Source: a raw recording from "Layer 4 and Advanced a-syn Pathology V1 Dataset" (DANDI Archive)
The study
Alpha-synuclein preformed fibrils, which seed Lewy-like aggregates, were injected into mouse primary visual cortex (V1), and neuronal calcium was later imaged there in living mice. Layer 4 was followed at 3-6 months, and an advanced stage in Thy1-jRGECO1a mice at 11-13 months. The file does not say whether this mouse received fibrils or was a control.

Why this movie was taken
It is one of many runs collected to follow V1 activity; this one is 13 months after injection. It is labelled DG, read as drifting gratings; stimulus times are not stored. Two-photon imaging shows jRGECO1a, a red calcium indicator in excitatory neurons that brightens when they fire; it does not label aggregates. Left: fluorescence. Right: rise above each pixel's 30th percentile in this clip, 0% (black) to +22% (white); fine speckle is noise and embossed edges are tissue motion. The clip covers 59.6 s in 150 frames, 0.4 s apart, from raw frames 700-1299 of 1500 (10 Hz). Four raw frames are averaged per frame, then aligned and smoothed in time and space, so brief events are blurred. No bleaching correction is stated. Spatial scale is not recorded; orientation may be rotated or mirrored.

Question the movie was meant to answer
During this run, does calcium fluorescence change in this field, and if so where, when and for how long?

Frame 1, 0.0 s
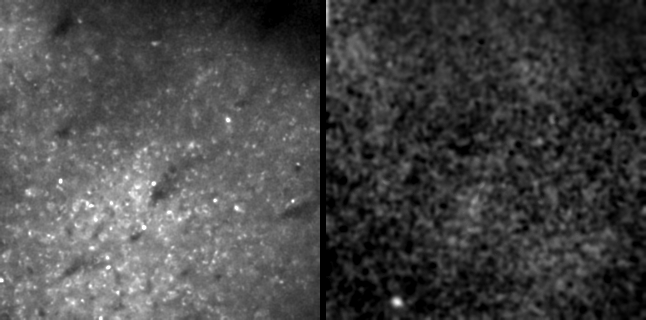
This is a patch of living mouse visual cortex, where excitatory neurons carrying jRGECO1a sit among a dense neuropil of dendrites and axons, fed by blood vessels that appear as dark, unlabelled gaps and streaks. When a neuron fires, voltage-gated channels let calcium in; calcium binds the indicator, which brightens quickly and then fades. In Thy1-jRGECO1a lines the cell-body signal halves in only about 110-180 ms after a visual response (PMC6181368), so a signal lasting seconds needs calcium to be kept high. In healthy V1, drifting gratings drive sparse sets of neurons tuned to orientation and direction. The run asks how much of that activity occurs here 13 months after injection, although neither the stimulus times nor this mouse's treatment is known.

At the start, most of the population is near its resting calcium level: the change map is mostly noise, with at most a faint, diffuse lift in patches of neuropil. The exception is one compact site away from the vessels, near the edge of the field, already about 20% above its baseline; it is probably a soma or thick process caught during or just after firing, since its onset precedes the clip. The many steady bright puncta show indicator content, not activity. Some may be unresponsive jRGECO1a stored in lysosomes, as found in V1 neurons (PMC4846379), and they cannot be read as synuclein aggregates.

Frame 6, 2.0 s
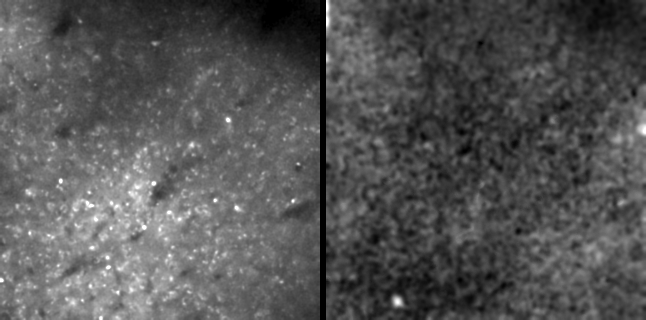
A second group of neuronal elements has now become active. At the field's margin, beyond the obliquely cut vessel, a compact site that was near baseline at 1.6 s is about 20% raised by 2.0 s, and the surrounding neuropil lifts with it, more weakly and reaching well along that side of the field. A rise within one frame fits calcium entry during a spike burst; because each frame is blended with its neighbours, the true onset may be slightly later than it looks. The compact site is probably a soma or thick process, and the haze is probably summed calcium in many dendrites and axons sharing input. The brain barely moves sideways between 1.6 and 2.0 s, so displacement at the image edge is an unlikely cause. Whether a grating triggered the rise is unknown.

The first active site has stayed high for the full 2 s, which weakens my reading of it as the tail of one brief burst: jRGECO1a should have faded visibly. Repeated firing or slow calcium clearance is more likely, though a slow focal shift is possible. Elsewhere there is no clear new response.

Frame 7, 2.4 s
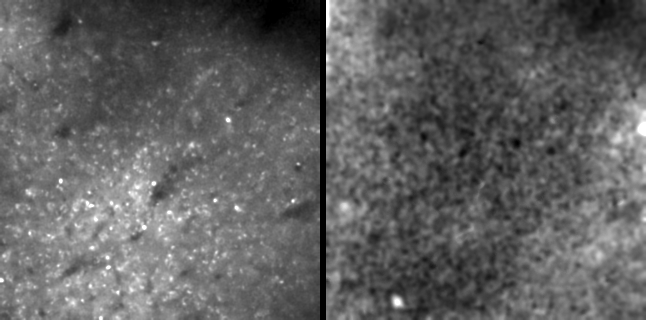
The shared response is at its strongest, and it is a field-wide event with emphasis on the flanks. The compact site at the margin beyond the oblique vessel is about 33% above its baseline, the tissue around it roughly 19%, and the opposite flank has lifted too, while the middle of the field gains only a few per cent. The apparent build-up since 2.0 s may be one sudden calcium rise spread over neighbouring frames by smoothing, so it need not mean that spiking is still growing. The oblique vessel brightens with the tissue, so part of the haze is light from above or below the imaging plane and cannot be assigned to local dendrites alone.

Shared network input, perhaps visual or arousal-related, would explain so many processes rising together. The steady puncta keep their sharpness and contrast and the brain does not shift, which argues against a focal change or a general gain in brightness. Stray light could add to the diffuse part, but not easily to the compact spots. Within the opposite flank a small site has newly appeared, and another lies at the margin below the strong one; both may be additional active somata or processes.

The first site remains high, further favouring repeated firing or slow clearance over a single brief burst.

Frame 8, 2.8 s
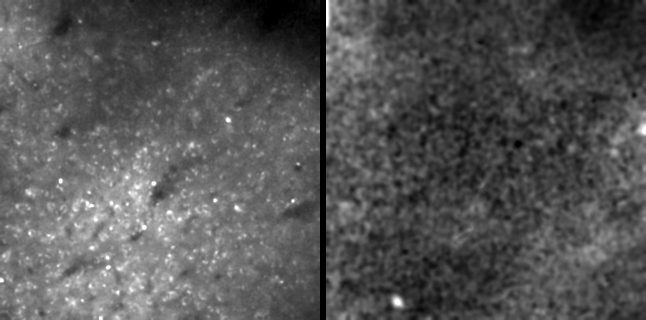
The shared response is already ending. Both flanks fall together, and the compact site at the margin beyond the oblique vessel drops from about 33% to 21% above baseline. The level at 2.8 s closely matches that at 2.0 s, so the event rises and falls as a mirror image about 2.4 s. That is the shape expected when a change shorter than one frame is blended into its neighbours; it does not show the drawn-out tail that slow calcium clearance would add. A brief volley of spikes across many neurons, with fast release of calcium from jRGECO1a as in other Thy1-jRGECO1a mice (PMC6181368), would fit.

The small site in the opposite flank and the one at the margin below the strong site have faded too. They were brief at most, so calling them active somata remains tentative. The brain has not shifted sideways during the fall, so displacement does not account for it.

The first site stays high while the rest declines, so its calcium is not simply following the population. Sustained firing or slow clearance still fits best.

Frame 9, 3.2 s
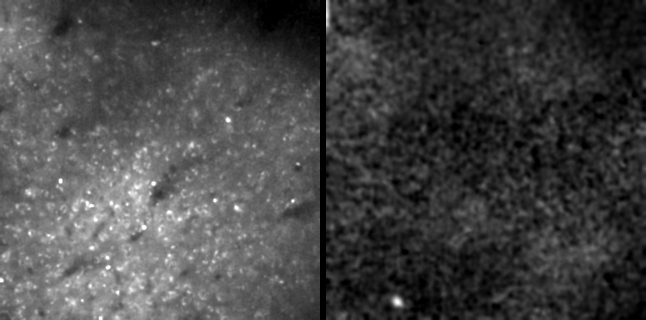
The population has dropped back close to resting calcium, ending the episode. The compact site at the margin beyond the oblique vessel, still strongly raised at 2.8 s, is now indistinguishable from its surroundings, and neuropil has dimmed across most of the field, leaving only faint patches near that vessel and in the opposite flank.

The whole event therefore fits one change lasting about 0.4 s or less, which smoothing has spread over three frames. Such a rapid return is not a problem for a calcium signal: in Thy1-jRGECO1a mice the cell-body response halves in about 110-180 ms (PMC6181368), so a brief volley of spikes can be gone by the next frame. Sideways movement stays slight throughout, and the steady puncta stay equally sharp, so tissue shift is an unlikely cause. A brief flash of stray light could mimic the diffuse part, though it would not favour the flanks or single compact sites.

The first site stays high as the population quiets, so its signal does not depend on the shared episode; sustained firing, slow clearance or a local focal change remain possible.

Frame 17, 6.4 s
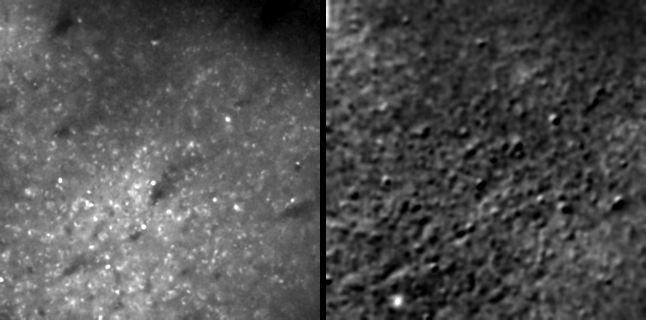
The tissue shifts in this interval, and no new firing can be confirmed. The population stays near resting calcium until about 4.4 s, with only a faint neuropil lift in one flank. From 4.8 s, paired bright and dark edges appear on puncta and vessels across the field, strengthen by 5.2 s and persist to 6.4 s. Active neurons would brighten without matching dark rims, so this is displacement of the brain under the objective. Because it lasts well over a second, a change of posture or a bout of movement is more likely than a single breath or heartbeat, but behaviour is not shown. By 6.0 to 6.4 s neuropil is also slightly brighter, most clearly in the flank below the oblique vessel; arousal-related input could do this, but so could a focal change.

The first site stays high before and during the shift, without a dark partner. That argues against simple sideways motion and favours sustained firing or slow calcium clearance, now for over 6 s.

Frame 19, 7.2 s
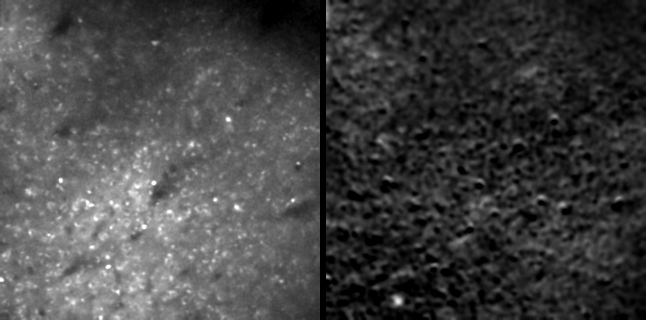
The brain has slid back along one axis only, and the neuropil is settling toward resting calcium. The paired bright and dark edges on puncta and the oblique vessel are slightly softer at 6.8 s and weaker by 7.2 s. They have not vanished, and the bright rims now sit more directly opposite the dark ones, because a displacement of about half a pixel remains along the other axis.

The neuropil lift, including the flank below the oblique vessel, crests at 6.4 s, holds much of its height at 6.8 s and then falls across most of the field, leaving a faint remnant there. Calcium clearance after a weak shared input, arousal-related or visual, could do this. A focal change is less well supported, since the steady puncta keep their contrast, but the overlap with movement leaves the cause open.

The first site remains the only strong local signal, now beyond 7 s, and it eases from about 24% to 19% above baseline. Persisting as the displacement changes favours prolonged firing or slow clearance.

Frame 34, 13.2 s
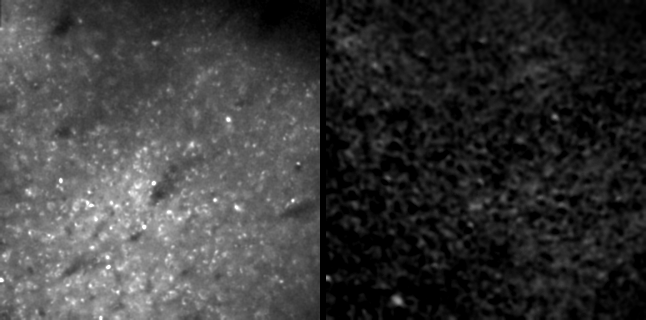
The population ends this interval quieter than it began, after further brain movement and a brief, weak neuropil lift. Paired bright and dark edges strengthen again at 8.0 to 9.2 s, so the easing at 7.2 s was only a pause; renewed movement is likely. By 10.4 s the brain has swung back and the edges have softened, and neuropil is diffusely brighter across much of the field, fading by 11.2 s. This crest comes about 4 s after the one at 6.4 s, itself 4 s after the event at 2.4 s, an even spacing that hints at a timed shared input, such as a repeating visual stimulus, although movement overlaps two of the three. At 13.2 s most neuropil is near its reference level, darkest in the flank around the first site.

That site falls from about 20% to 13% above baseline, most steeply around 10 s. Over 13 s is far beyond one burst's decay, so waning repeated firing or unusually slow clearance is plausible; local bleaching could also contribute. A small site in the same flank, faintly raised at 11.2 to 12.0 s, is gone by 13.2 s, too weak to call a response.

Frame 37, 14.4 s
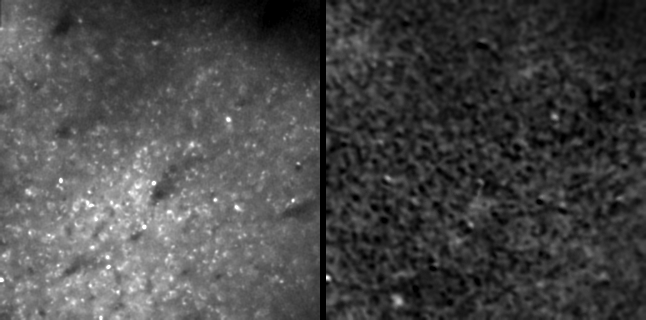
A weak shared lift returns on schedule. The neuropil recovers from its dip from 13.6 s and crests at 14.4 s, about 2-3% above the trough, clearest in the flank around the first site, which had been darkest. This is the fourth field-wide crest at an interval of close to 4 s, after those at 2.4, 6.4 and 10.0-10.4 s. So regular a rhythm points to timed input rather than chance drift: many dendrites and axons may be driven weakly by a repeating visual stimulus, though light from a display reaching the detector could follow the same clock, and stimulus times are not stored. The brain stays slightly displaced but almost still through the rise, so movement does not explain it, and no distinct soma joins.

A faint patch beside the central vessel, already present at 13.2 s, becomes a little clearer. It borders the vessel, so a shift of the vessel edge or a change in its diameter could mimic local calcium entry.

The first site holds its reduced level, only slightly brighter with the lift, so it now stands out less. This keeps its calcium largely independent of the population, as before.

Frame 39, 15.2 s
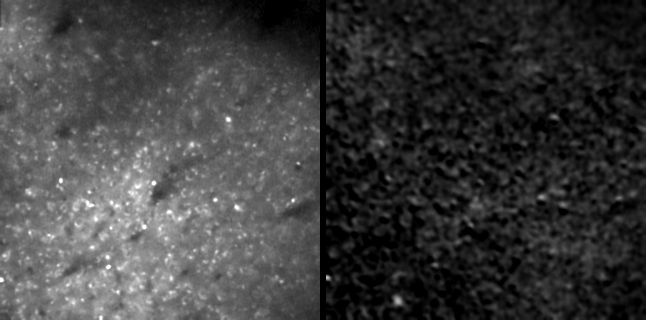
The weak neuropil lift is already reversing: fluorescence falls partly by 14.8 s and further by 15.2 s, when the flank around the first site is again near its reference level. Clearance of calcium from many dendrites and axons after a brief shared input fits, and each earlier crest was likewise over within about a second. The flank that refilled most now sinks most, back toward its state at 13.2 s, and no distinct soma rose with the lift, so the signal stays diffuse and stray light or out-of-plane neuropil could contribute. Movement is a poor explanation, because the brain holds nearly the same slight displacement from 14.4 to 15.2 s; the paired edges that remain on some puncta reflect that steady offset.

The first site stays raised while its surrounding neuropil darkens, so its signal is not simply the flank's brightness; prolonged firing or slow calcium clearance remains plausible. The patch beside the central vessel dims but persists, and its origin is still unclear.

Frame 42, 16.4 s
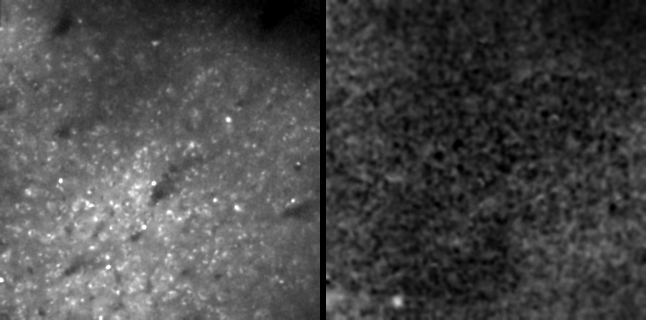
The neuropil stays near resting calcium until 16.0 s, then brightens across both flanks within one frame, while the middle of the field lags. The lift is clearest below the oblique vessel and along the opposite margin, including a broad patch in the corner beside the first site. This repeats the two-flank pattern of 2.4 s, but weakly and without a distinct new soma. A fast rise fits calcium entering many dendrites and axons under shared, possibly visual or arousal-related, input. But paired edges on puncta, still present at 16.0 s, soften at the same moment, so the tissue is also resettling, and a small tilt or focal change could raise both flanks. Whether the lift outlasts this shift will help separate the two.

The first site holds its level through both the dark phase and the lift, so its calcium still looks independent of the population. The patch beside the central vessel loses its compact form and becomes a faint streak, which makes a shifting vessel edge more likely than a firing cell.

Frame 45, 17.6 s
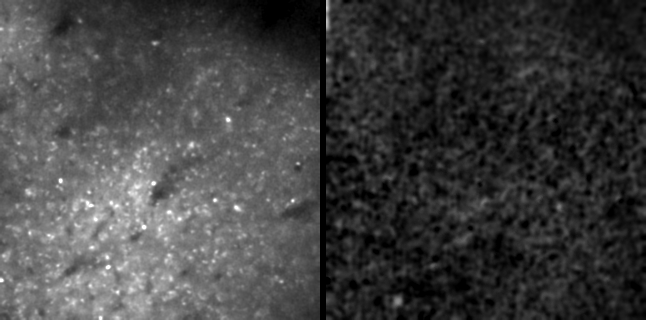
The weak neuropil lift ends after about a second. It holds until 16.8 s, strongest below the oblique vessel and reaching along that margin, then thins by 17.2 s and is close to resting level across most of the field by 17.6 s. A graded fall over two frames fits calcium clearing from many dendrites and axons after brief shared input, and the duration resembles the earlier episode. However, no distinct soma joined in, and a thin bright strip grows at the opposite image edge as the lift fades, so the tissue is shifting again. The lift did not outlast the movement, leaving a small tilt or focal change equally plausible. A spot newly raised at 17.6 s coincides with a steady bright punctum, so it is probably displaced too.

The first site persists but dims between 16.8 and 17.2 s, alongside the neuropil. Its independence, which I stressed earlier, is therefore not complete: shared background or focus probably adds to its signal, although waning firing could also lower it.

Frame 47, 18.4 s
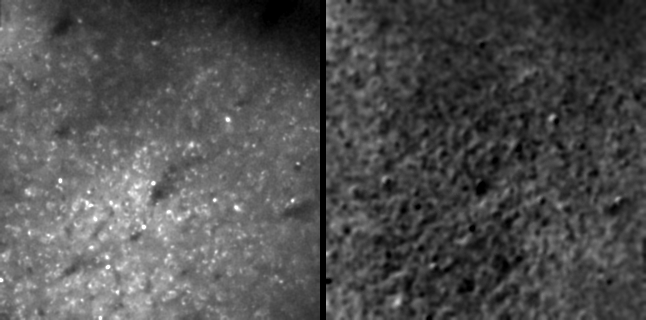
Another shared neuropil lift arrives while the brain is moving. At 18.0 s paired bright and dark edges appear on puncta across the field and sharpen by 18.4 s. Most share one axis, including a clear pair on the bright punctum above the oblique vessel, so the tissue has moved largely as a unit, probably through posture or a bout of movement.

Neuropil brightens at 18.0 s and further by 18.4 s, below the oblique vessel and along the opposite margin, while the lower middle stays dark. The crest falls 4 s after the one at 14.4 s and fits the series that began at 2.4 s. Because the 14.4 s crest came while the brain was almost still, movement is not needed to produce these lifts; a repeating visual input to many dendrites and axons, or light from its display, would keep such time. Arousal accompanying the movement may add to this one. Still, no distinct soma is recruited, so the source stays open.

The punctum raised at 17.6 s loses its signal, supporting displacement rather than firing. The first site remains raised without a clear gain; prolonged firing or slow calcium clearance remains possible.

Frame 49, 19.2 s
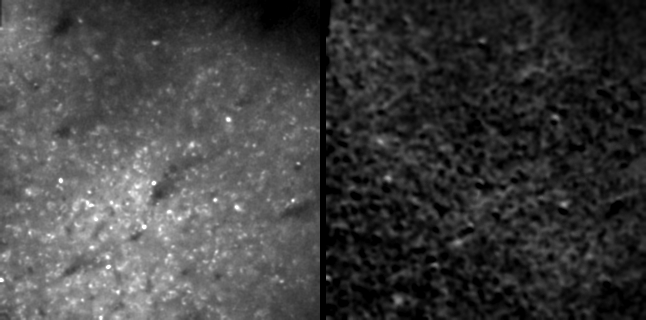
The weak neuropil lift collapses: it thins by 18.8 s, then fluorescence drops close to its reference level over most of the field by 19.2 s, leaving faint remnants below the oblique vessel and in the opposite flank's upper part. Calcium clearing from many dendrites and axons would fit, since earlier crests also faded within a second. The fall coincides with a change in the paired edges and newly exposed blank border at the image edge, so renewed brain movement probably adds to it.

Against this darkening, a small site beside the short vessel in the opposite flank, faint at 18.8 s, stands out by 19.2 s. It brightened before, at 11-12 s and around 15 s, when the brain was displaced in a similar way, and most of its changes follow the brain's position together with overall brightness. A shifted vessel border is therefore a better explanation than a soma starting to fire. A nearby raised spot coincides with a steady bright punctum, so it is probably displaced.

The first site persists but dims with the field, again suggesting that background adds to its signal.

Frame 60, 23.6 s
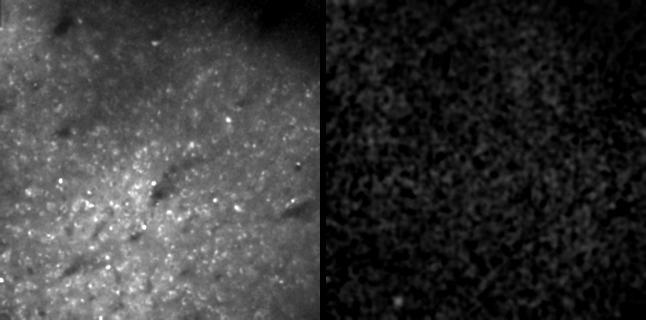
The brain resettles and the population returns to resting calcium, with weak, shared brightenings on the way. Paired bright and dark edges are still widespread at 20.0 s, along a changed axis, but are mostly gone by 20.8 s. The neuropil crests at about 20.4 s, dims by 21.6 s, lifts diffusely again at 22.0 to 22.8 s, most clearly below the oblique vessel, and falls across the field by 23.6 s. The crest at 22.4 s again comes 4 s after the last large one, with the smaller one midway between. The brain is almost motionless during the 22.4 s lift and the puncta stay sharp, so neither movement nor focus accounts for it. Weak, timed input to many dendrites and axons fits, perhaps from repeating gratings, but no distinct soma joins and stray display light would look similar.

The site beside the short vessel fades as the tissue settles and returns only faintly at 22.0 s, consistent with a shifted vessel border.

The first site blends into the 22.0 s lift, yet at 23.6 s is the only clear local signal, now about 9% above baseline. Its persistence in settled tissue makes sideways motion an unlikely cause; prolonged firing or slow clearance remain possible.

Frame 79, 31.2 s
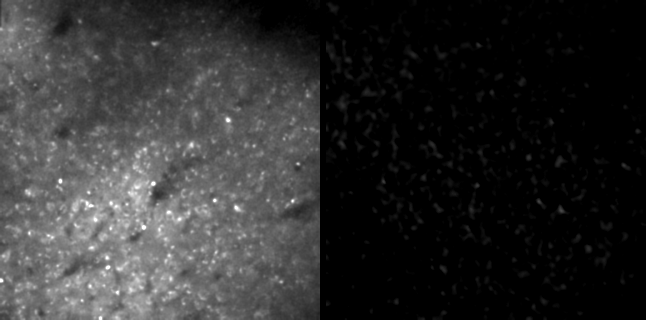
The first site, raised since the clip began, sinks into its surroundings. It is clear at 23.6 s, weaker at 24.8 s, faint by 26.0 to 27.2 s and no longer distinguishable on the change map by 30.0 s, when it exceeds its surroundings by only 2-3%. This ends a nearly steady decline that began around 7 s, far too slow for one burst's decay. It fits repeated firing that wanes, or a cell clearing a prolonged calcium load slowly. Focal drift is a poor explanation, because the other steady puncta keep their sharpness and none shows a comparable loss.

The neuropil brightens weakly across the field at 24.8 to 26.4 s, dims by 28.8 s, partly recovers at 30.0 to 30.4 s and falls near or below its reference level almost everywhere by 31.2 s. The crests at 26.4 and 30.4 s keep the 4 s spacing, so timed shared input may continue, though no distinct soma joins. Beneath them the whole field is dimming slowly, by several per cent since the start, and the puncta lose a little contrast with it; gradual bleaching or falling excitation could do this, while the rebounds come from the repeating lifts.

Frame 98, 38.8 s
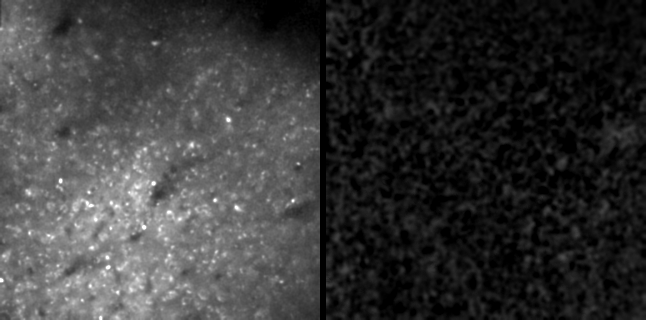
The population stays close to resting calcium, with three weak, field-wide lifts and no neuron clearly joining any of them. Neuropil rebounds from its dip by 32.4 s, dims by 33.2 s, lifts again at 34.0 to 34.4 s, most clearly in the flank below the oblique vessel, falls below reference almost everywhere at 35.2 s, stays low through 37.6 s, and brightens once more by 38.8 s. The crests at 34.4 and 38.8 s roughly keep the 4 s spacing, with the smaller 32.4 s crest midway. Paired bright and dark edges are not evident and the puncta keep their contrast, so movement and focus contribute little. Weak timed input to many dendrites and axons could produce the lifts, as could display light reaching the detector. The rebounds also argue against bleaching as the main cause of the dips.

At 38.8 s a faint, broad patch near the margin beyond the oblique vessel, close to the site that was active at 2.4 s, rises slightly above the rest; it may be local neuropil activity, but is too weak to call a response.

The first site does not return when the neuropil brightens, which favours its cell having quieted.

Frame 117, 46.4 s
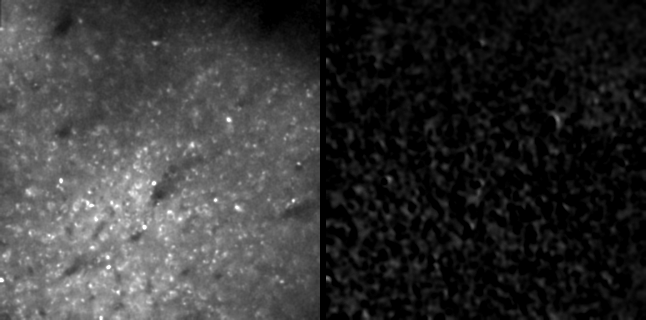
The population stays near resting calcium, and no neuron can be seen starting to fire. The diffuse neuropil lift of 38.8 s is gone by 40.0 s, and the broad patch near the lateral margin goes with it, leaving only speckle. That patch is therefore best left as brief, weak neuropil activity or fluctuation. Fluorescence then partly recovers at 42.4 to 44.0 s, dips at 45.2 s and partly returns at 46.4 s. Crests at 42.4 and 46.4 s still keep roughly the 4 s spacing of the earlier lifts, now under 1%, so weak timed input to dendrites and axons may continue, but stray light or small brightness changes would look the same at this size.

Slight sideways movement of the brain also returns. From 42.4 s a bright rim appears on the steady punctum above the oblique vessel, and by 46.4 s it is a clear crescent with a dark opposite side, with weaker edges on other puncta. Calcium entry would brighten the structure itself, so this is displacement, perhaps from a small posture change.

No signal like the first site's returns, which is consistent with its cell having quieted.

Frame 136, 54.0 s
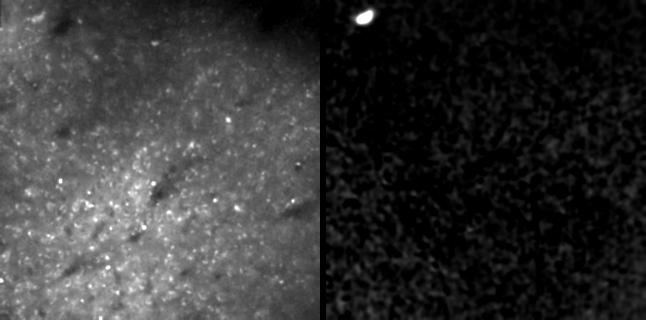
A neuronal element beside the vessel in the far corner has switched on, giving the clearest local response of the clip. It is at baseline until 49.6 s, just rising at 50.0 s and about 26% up by 50.4 s; it then climbs almost steadily to nearly 80% by 52.0 s and holds there through 54.0 s. The change map saturates from 50.8 s, but the fluorescence itself does not. An irregular, elongated structure brightens as a whole, without a dark partner. The brain does slide by under a pixel as the rise occurs, yet a step this large that persists while the tissue resettles is calcium entry rather than displacement. It is probably a soma or thick process. A climb lasting well over a second followed by a plateau outlasts one burst's decay, so repeated firing, perhaps to a preferred grating, or slow clearance is likely. A faint streak leading away at 52.8 s may be a neurite, but edges shifted by the movement could mimic it.

The surrounding neuropil lifts weakly around 50.4 to 51.6 s but falls by 52.8 s while the site stays high, so this is not population-wide activity. Elsewhere fluorescence dips at 47.6 s and partly recovers by 54.0 s; no second neuron clearly joins.

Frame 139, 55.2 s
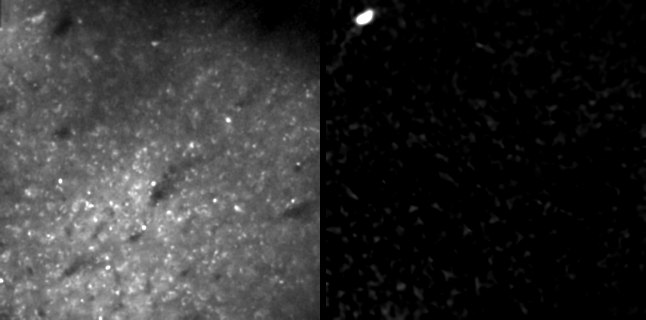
The active element beside the vessel in the far corner keeps a high calcium level while the neuropil around it goes quiet. The change map is saturated in every frame from 54.0 to 55.2 s, but the fluorescence shows the level: it peaks about 82% above baseline at 54.4 s and eases to about 72% by 55.2 s, with the outline nearly unchanged. The response has now lasted about 5 s. A plateau this long, with only a shallow fall, strengthens repeated firing or slow calcium clearance over one burst.

A thin, faint streak leading away from the site is again seen at 54.8 s and stands out at 55.2 s as the background darkens. It may be a neurite sharing the calcium rise, but it is barely above noise, and the brain is still slightly displaced, so a shifted edge is as likely.

Neuropil crests at 54.4 s, in step with the earlier lifts at 4 s spacing, eases by 54.8 s and falls to or below its reference level across most of the field by 55.2 s. Weak timed input or display light could produce that brief crest, and the site's persistence shows it is largely independent of it. No second neuron clearly joins.

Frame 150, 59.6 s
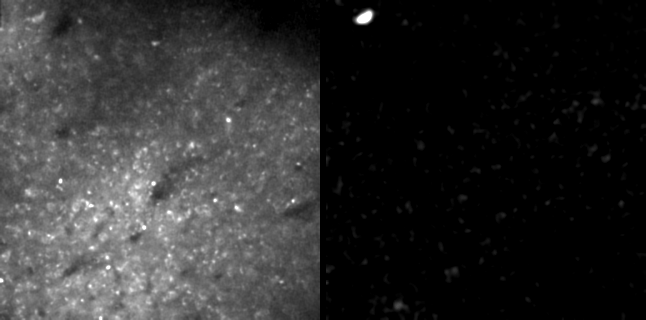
The active element beside the vessel in the far corner holds high calcium to the end of the clip, over 9 s after it switched on. Its fluorescence slips from about 72% to 66% above baseline, with a partial recovery around 57 s, and its outline hardly changes. The brain stays nearly still, so displacement is unlikely. Sustained or repeated firing could maintain this, as could slow clearance of a large calcium load. Its end is not recorded.

The thin streak is gone by 56.0 s, just as the brain returns toward its usual position, so a shifted edge is a likelier source than a neurite.

A small element beside the first site's old position brightens from 57.6 s, reaches about 8% above its baseline at 58.4 s and is still raised at the end. Its centre is offset by about one site's radius although the brain has not shifted by that much, so it may be a neighbouring process or another part of the same cell. A second, fainter site in that flank, about 2%, is too weak to call a response.

Neuropil stays near resting calcium, with faint lifts at 56.4 to 56.8 and 58.4 s that fade within a second, again in step with the earlier rhythm. Nothing here identifies the mouse's treatment or a fibril effect.

